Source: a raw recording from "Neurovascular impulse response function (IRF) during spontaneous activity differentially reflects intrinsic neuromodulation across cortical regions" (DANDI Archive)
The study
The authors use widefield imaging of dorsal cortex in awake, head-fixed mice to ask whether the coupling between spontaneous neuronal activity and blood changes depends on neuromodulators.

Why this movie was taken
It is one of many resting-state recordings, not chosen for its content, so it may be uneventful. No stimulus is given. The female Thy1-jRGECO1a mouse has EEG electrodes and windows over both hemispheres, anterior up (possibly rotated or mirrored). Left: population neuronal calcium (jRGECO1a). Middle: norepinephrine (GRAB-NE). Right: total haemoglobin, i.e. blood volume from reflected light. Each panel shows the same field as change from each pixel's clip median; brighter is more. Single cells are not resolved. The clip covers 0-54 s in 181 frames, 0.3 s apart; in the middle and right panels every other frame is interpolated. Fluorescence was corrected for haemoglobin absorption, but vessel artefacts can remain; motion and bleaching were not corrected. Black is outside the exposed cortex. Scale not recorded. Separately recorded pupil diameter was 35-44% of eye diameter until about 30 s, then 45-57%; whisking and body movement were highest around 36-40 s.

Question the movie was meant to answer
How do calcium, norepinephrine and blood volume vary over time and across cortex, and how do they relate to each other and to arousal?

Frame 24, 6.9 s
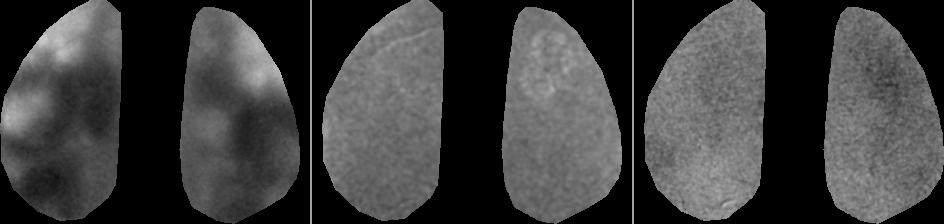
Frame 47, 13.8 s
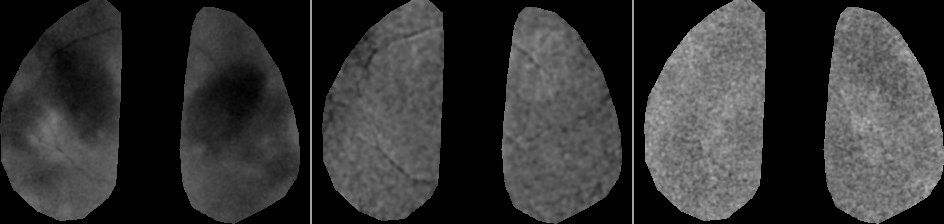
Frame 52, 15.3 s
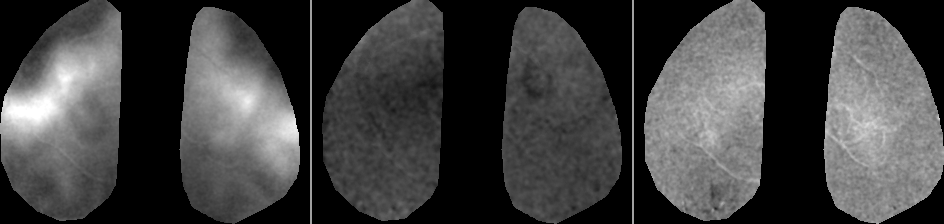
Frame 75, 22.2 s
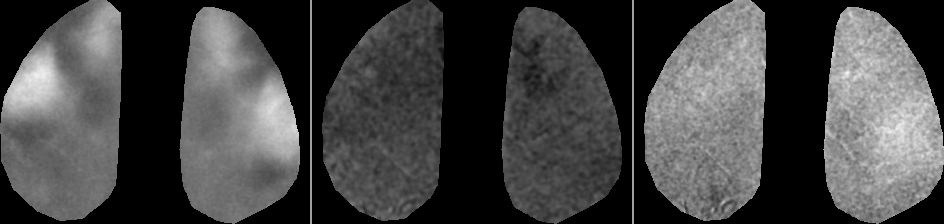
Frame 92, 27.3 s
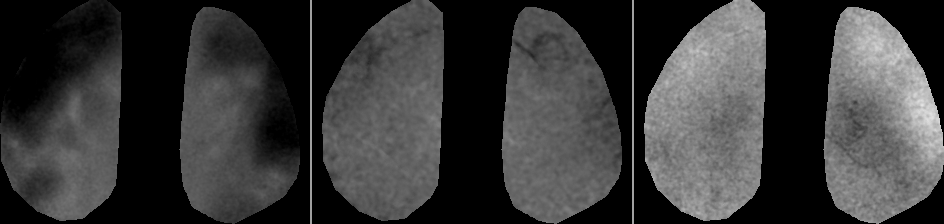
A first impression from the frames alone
A fixed, compact pair of anterolateral foci is recruited repeatedly across arousal states. Seen: small, sharply bounded calcium spots return to nearly the same place in each hemisphere, on one side or both, at 16.8, 31.8, 50.4 and 53.1 s. The left spot also appears at 6.0 s, and the right at 32.4, 36.6, 36.9 and 50.7 s. They occur with a small or wide pupil, and when GRAB-NE is low (50.4 s) or rising (53.1 s). The earlier notes treat them as separate flashes. Inference: this is one discrete module with callosal or shared thalamic drive, perhaps an orofacial or whisker motor area that is active during small movements, or an intrinsic hub. Its size and fixed position differ from the broad lateral bursts.

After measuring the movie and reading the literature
Paired front-side cortex spots recur at fixed sites
In a resting mouse, one small patch towards the front and side of each cortical hemisphere keeps lighting up in the same place, usually with its mirror partner, and does so again in two other recordings of this mouse and in one recording of a second mouse, as expected for an ordinary mirrored functional area of cortex.

Three tests the interpretation needs could not be run: atlas registration, full-rate left-right timing, and triggering on face or lick video. So the area's name, its trigger and the route of its synchrony remain untested.

The observation itself is correct. The named frames show small calcium spots at the same anterolateral place in each hemisphere, and the greatest band-passed variance in the clip lies on them. Counted as separate episodes, the left site fires 15 times and the right 12, against about one at an average place and at most 11 and 10 at sampled places elsewhere in the same hemisphere.

The spots are unlikely to be a blemish. Blood volume follows calcium at 8 of 8 foci in the four bilateral clips, beyond shifted controls, and that correlation is local: each focus is above the 99th percentile of its hemisphere, though in the second mouse the best pixel is 9-15 px away. The pair recurs in 3 of 3 other bilateral calcium movies, two of this mouse and one of a second, though weakly in rec_16137873. The mutant-sensor movie shows vessel-like lines and no comparable flashes; one line falls near the place scaled from the left focus, and that control is another mouse and colour channel. Median subtraction and excerpting cannot create the flashes; the band-pass does favour their size.

The two sides correlate at 0.78 with no resolvable lag, against at most 0.31 after shifting. Most episodes have a partner within one frame (18 of 22), but 14 of 66 event frames are one-sided at that instant. In this clip events occur with small and large pupil alike and without relation to coarse whisking or global norepinephrine. In the three other clips they were somewhat larger with small pupil, so state-independence is not general.

What fails is the idea that this pair is special. Some 13 to 16 fixed recurrent sites appear per clip, and in 3 of 3 other clips some place elsewhere in each hemisphere is as active. Seed maps show a local patch and its mirror, not a hub. The simplest reading is an ordinary sensorimotor area with homotopic coupling, possibly orofacial or forelimb, and by an inferred scale lateral for classical ALM.

The source paper was not found, so its text is unseen; the record does not mention these foci. The general result is published: compact mirrored domains (PMC10174627), stable across sessions including with jRGECO1a (PMC7179949), and focal awake homotopic motor maps (PMC5648115). The finding is real and expected, in two mice only; its interest is low.

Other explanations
1. Optical or vessel feature, haemodynamic residue, window edge or processing, about 3%. For: the left spot lies near a surface vessel's bend; HbT and GRAB variance are above average there in the main clip; in the mutant-sensor movie the place scaled from the left focus reaches the 99.1th percentile (right: 65.4th), but the map there shows vessel-like lines, at 0.37% SD, and no pixel-frame exceeds 1.8%. That is another mouse, colour and preparation, so a partial control. Against: smooth, positive-skewed transients; calcium and HbT variance maps barely match (r 0.26, -0.03, -0.06, 0.05); blood volume follows calcium locally at 8 of 8 foci; recurrence in a second mouse. Clip-median subtraction cannot add flashes; calcium frames are not interpolated.
2. Special intrinsic hub, about 4%. For: top-ranked in main. Against: 13-16 recurrent sites per clip; in 3 of 3 other clips some sampled place elsewhere equals or exceeds its episode count on each side (e.g. 15 vs 12); seed maps are local plus homotopic.
3. Small-movement trigger, about 20%, a sub-case of the best explanation. For: a published lick-related signal in anterolateral motor cortex. Against: r with 2 s whisking means -0.18 to 0.13, too coarse to exclude licks or twitches.
4. Callosal vs shared thalamic drive: untestable at 0.3 s.

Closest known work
Nearest: PMC10174627 (opened, passages): ICA of widefield calcium in mice on a rotating disk gives about 115 domains per hemisphere, components with multiple activation areas typically owing to bilateral symmetry, and separate lateral and medial motor regions. Same: compact mirrored domains, lateral motor included. Differs: imaging through skull, not an event list for one pair. Left as new: only the event counts for this pair in this dataset.
PMC7179949 (opened, passages): LocaNMF maps consistent across sessions, including a jRGECO1a mouse. Differs: task data in the main set, atlas-seeded.
PMC5648115 (opened, passages): awake Thy1-GCaMP6 homotopic motor maps, infraslow left-right motor r 0.95 in an example, more focal awake than anaesthetised. Differs: broad seeds.
PMC5328594 (opened, passages): spontaneous motifs, homotopic and barrel-motor maps.
PMC7332290 (opened, passages): anterolateral motor signal tied to licking; a lead on function only.
PMC6510533 (search abstract only): ongoing fluctuations largely bilateral, less so in secondary motor cortex, especially during task engagement.

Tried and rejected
Vessel/optical origin (variance maps; HbT specificity; mutant-sensor movie). First HbT lag test used a panel offset 10 px wrong; discarded and repeated correctly. Whisking and global NE coupling: r -0.18 to 0.13 and -0.22 to 0 across clips, behaviour only in 2 s means. Arousal difference: none clear in main; in the 3 other bilateral clips band-passed rms was larger with small pupil at 6 of 6 foci (e.g. 1.64 vs 1.12), untested statistically, which goes against strict state-independence. Lag asymmetry between hemispheres: unresolved at 0.3 s. Surround anticorrelation in a check ignored, since the band-pass makes it.

